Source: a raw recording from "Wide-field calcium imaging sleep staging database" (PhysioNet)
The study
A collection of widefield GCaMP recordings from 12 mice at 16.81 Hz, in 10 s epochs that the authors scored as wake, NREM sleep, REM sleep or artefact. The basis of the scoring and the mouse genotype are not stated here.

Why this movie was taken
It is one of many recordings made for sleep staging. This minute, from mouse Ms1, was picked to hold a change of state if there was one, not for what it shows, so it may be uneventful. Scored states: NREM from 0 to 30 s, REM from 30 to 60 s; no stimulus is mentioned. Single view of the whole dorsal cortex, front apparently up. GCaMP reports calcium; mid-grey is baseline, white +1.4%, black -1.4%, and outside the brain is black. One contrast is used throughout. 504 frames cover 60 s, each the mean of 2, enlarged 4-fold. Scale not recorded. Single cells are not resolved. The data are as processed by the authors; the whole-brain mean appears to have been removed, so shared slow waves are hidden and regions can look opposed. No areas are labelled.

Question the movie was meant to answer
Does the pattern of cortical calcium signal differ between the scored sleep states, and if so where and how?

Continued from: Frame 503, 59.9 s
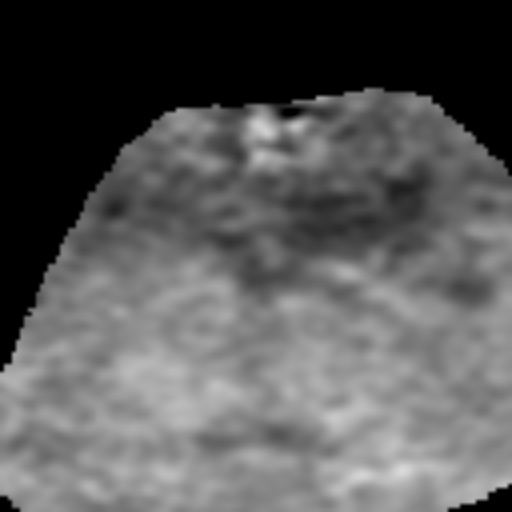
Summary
Cortical areas linked by thalamic and callosal connections tend to change activity together, and GCaMP reports this as regional calcium relative to the brain-wide average. In scored NREM, frontal cortex, probably motor, rose repeatedly for about half a second to three seconds (0-2.5, 6.7-8, 11-13, 16.8, 18.5-20.5, 23.0-23.8 and 24.7-28 s), as local slow waves might. Most rises favoured one hemisphere, often the right; the one at 26-27.6 s was the most even. The pattern also reversed, with an abrupt middle and posterior rise at 3.1-3.4 s and a frontal low at 4-5 s. Near 8 s, movement and blood in the dural sinuses probably produced edge bands and a branched midline high, and the branched pattern returned near 17 s.

No abrupt change marked 30 s. Right frontal calcium was still raised at 31.7 s, then both frontal areas were low by 35.3 s. After partial recovery, frontal lows dominated from about 43 s, with brief easings near 54.9 and 56-57 s. Posterior cortex, probably visual and retrosplenial, surged on both sides from 44.5 s, most clearly at 44.6, 46.2, 47.3, 48.3-49.3 and 58.4-59.4 s. A raised strip at the posterior edge lay behind the sinus fork and is probably blood or non-cortical tissue. The front-to-back contrast weakened but remained at 59.9 s.

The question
Yes, within this minute, with limits. Brief frontal rises in NREM (0.0, 20.2 and 26.2-27.6 s) gave way in REM to longer bilateral frontal lows (44.6, 52.2 and 58.7 s) with surges in posterior cortex (44.6, 46.2 and 58.7 s). The change was gradual, over roughly 4-14 s after the scored switch, whose own timing is known only to 10 s. In other mice motor cortex was suppressed in REM while visual and retrosplenial cortex were more active (PMC9653484). REM recordings of three other mice in this collection also show low frontal and raised posterior medial calcium, though in two of them it began in scored NREM, and another REM recording of this mouse shows it only weakly. Brief frontal lows also occur here in NREM (4.9 s) and in this mouse awake, so duration separates the states better than sign. Mean removal hides shared activity and can create opposition, so absolute frontal silence is not shown. Blood and movement may contribute.

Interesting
1. Frontal lows in REM kept a nearly fixed rear border while their depth fluctuated on both sides, often deeper on the right. Weaker thalamic drive to a defined motor territory could explain this. I am fairly sure of the pattern, unsure of the cause. Atlas registration, data without mean removal and simultaneous thalamic recordings across many transitions would test it.

2. Posterior surges in REM rose by about 0.3% within a fraction of a second at 44.5 and 58.5 s while middle cortex and the posterior-edge strip did not change, and narrowed to paired medial patches at 48-49 and 59 s. They could be retrosplenial and visual events like the PGO wave-like activity reported in other mice (PMC9653484). I am fairly sure they are local, unsure of their generator. Pontine, eye-movement and hippocampal recordings with haemoglobin-corrected imaging could test this.

3. The dural sinus pattern appeared near 8 and 17 s in scored NREM, first with probable movement, later without the edge bands but just after a brief frontal rise. It could reflect microarousal-linked blood changes. I am fairly sure it is vascular in shape, unsure of the trigger. Reflectance imaging with EMG and pupil recording could separate blood, movement and arousal.

